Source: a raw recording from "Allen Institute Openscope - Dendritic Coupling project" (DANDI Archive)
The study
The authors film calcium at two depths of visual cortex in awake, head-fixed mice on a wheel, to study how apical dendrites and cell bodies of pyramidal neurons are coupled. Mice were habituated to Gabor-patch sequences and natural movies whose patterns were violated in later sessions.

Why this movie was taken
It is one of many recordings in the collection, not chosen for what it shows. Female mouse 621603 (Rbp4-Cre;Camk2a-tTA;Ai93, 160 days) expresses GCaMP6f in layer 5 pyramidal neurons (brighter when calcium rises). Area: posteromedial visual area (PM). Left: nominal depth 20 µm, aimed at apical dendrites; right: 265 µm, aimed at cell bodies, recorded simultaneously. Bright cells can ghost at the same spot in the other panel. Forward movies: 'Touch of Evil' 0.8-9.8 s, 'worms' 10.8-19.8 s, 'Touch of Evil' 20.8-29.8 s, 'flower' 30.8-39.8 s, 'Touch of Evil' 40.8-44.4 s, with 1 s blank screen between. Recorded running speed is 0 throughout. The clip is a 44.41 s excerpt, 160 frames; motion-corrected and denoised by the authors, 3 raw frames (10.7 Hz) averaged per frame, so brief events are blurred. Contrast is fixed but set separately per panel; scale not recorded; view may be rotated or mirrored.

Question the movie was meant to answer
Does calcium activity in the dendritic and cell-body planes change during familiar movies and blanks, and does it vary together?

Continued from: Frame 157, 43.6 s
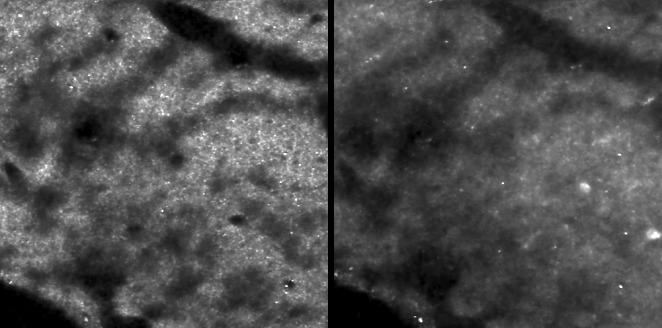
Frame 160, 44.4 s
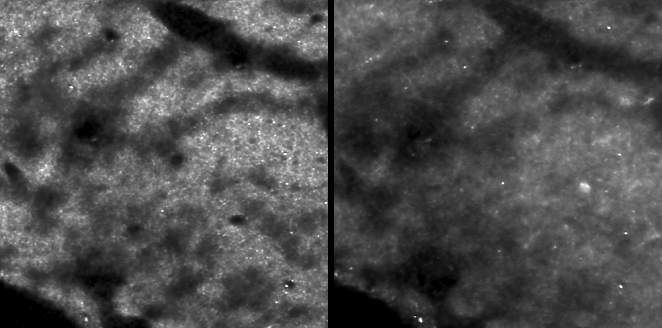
The edge-clipped layer 5 structure stops its burst about 3 s into "Touch of Evil", while activity near the vessel shadow outlasts it. The edge structure drops sharply by 43.9 s and is only a faint trace with fine extensions by 44.1 s, while neighbouring puncta hold steady, arguing against drift. Such rapid clearance suggests a dendrite or small clipped volume more than a whole soma. It collapsed at nearly the same film time in both earlier showings, so both the start and the end of its activity recur near one scene, and film locking gains further support.

Near the vessel shadow, the thin process stays bright through 44.1 s, and an irregular patch beside it peaks near 44.1 s and weakens by 44.4 s. They were also bright together when the clip began, so they may be parts of one neuron or share input.

The central soma is roughly level, a little above rest, and the tuft plane shows no convincing counterpart to the deep events. Across this clip, activity is sparse in films and blanks. Most coincidences between depths could be chance or shared drive, but two deep-tuft pairings recurred clearly at places where ghosting cannot explain them, which makes coupling plausible without proving it.

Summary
Layer 5 pyramidal neurons combine basal and perisomatic input with feedback onto their apical tufts. Back-propagating spikes and dendritic calcium spikes can link the compartments. Here GCaMP6f showed sparse, local activity, with no broad response in either plane to film onsets or blanks. Most events rose within a few tenths of a second and faded within about a second, as expected for brief bursts.

Several deep sites recurred. A compact site fired near 3.6, 19.3 and 23.5 s; a different one, lateral to the soma, near 8.7 and 29.6-29.9 s; and an edge structure near 3.4, 22.3-23.5 and 43.3-43.6 s. Tuft processes lit at 3.6, 14.2 and 24.9-25.1 s, among others, and many structures in both planes became active together at 30.7 s, during a blank. The one clear soma was nearly steady until a strong burst at 36.9-37.1 s during "flower"; it then took about 6-7 s to return near rest. Few other somata appeared. In V1 of the same mouse line, layer 5 somata were imaged at 375 µm (PMC10192216), so this 265 µm plane probably crosses mainly dendrites and other neurites.

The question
Partly answered. Individual structures in both planes change during films and blanks, but neither plane as a whole follows the stimulus: 0.0, 12.6, 26.0 and 44.4 s have similar background levels. The depths sometimes vary together in a repeatable way. An elongated deep process and an offset tuft cluster rose and fell together at 15.6, 26.8 and 36.6 s, and a small deep site paired with two beaded tuft processes at 22.1 and 42.5 s. Their separation excludes ghosting. At other times the depths differ: the elongated process fired at 8.7 s without the cluster, the branched tuft event at 24.9-25.1 s followed the other deep sites, and above the soma only a ghost-like ring appeared. Coupling is therefore plausible but unproven, because no tuft was traced to a soma and shared drive could produce the pairs. In V1, nearly all tuft events had somatic partners while about 40% of somatic ones failed to reach the distal tuft (PMC6974354), so deep events without a tuft match are expected. Traces from matched compartments over many repeats are needed.

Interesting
1. The recurrent deep-tuft pairs peaked in nearly the same frames, with the elongated deep process never later than its cluster. This could be one neuron's trunk and tuft, or a common input. I am confident the joint events are real, and unsure of their cause. Volumetric imaging from trunk to tuft in sparsely labelled cells would decide.

2. The edge structure burst and stopped at similar film times, about 2-3 s in, in all three "Touch of Evil" showings, and not in "worms" or "flower". The compact site did so in only two and also fired in "worms". Scene tuning of the edge structure is moderately likely, but it is one site among dozens. Many repeats with shuffled film order and receptive-field mapping would test it.

3. The soma's burst left a calcium tail of several seconds, through film offset, blank and the next film. Continued firing, slow clearance by indicator buffering, or cell stress could explain it. The tail is clear, though its peak is saturated; its cause is uncertain. Simultaneous cell-attached recording would separate spikes from clearance.

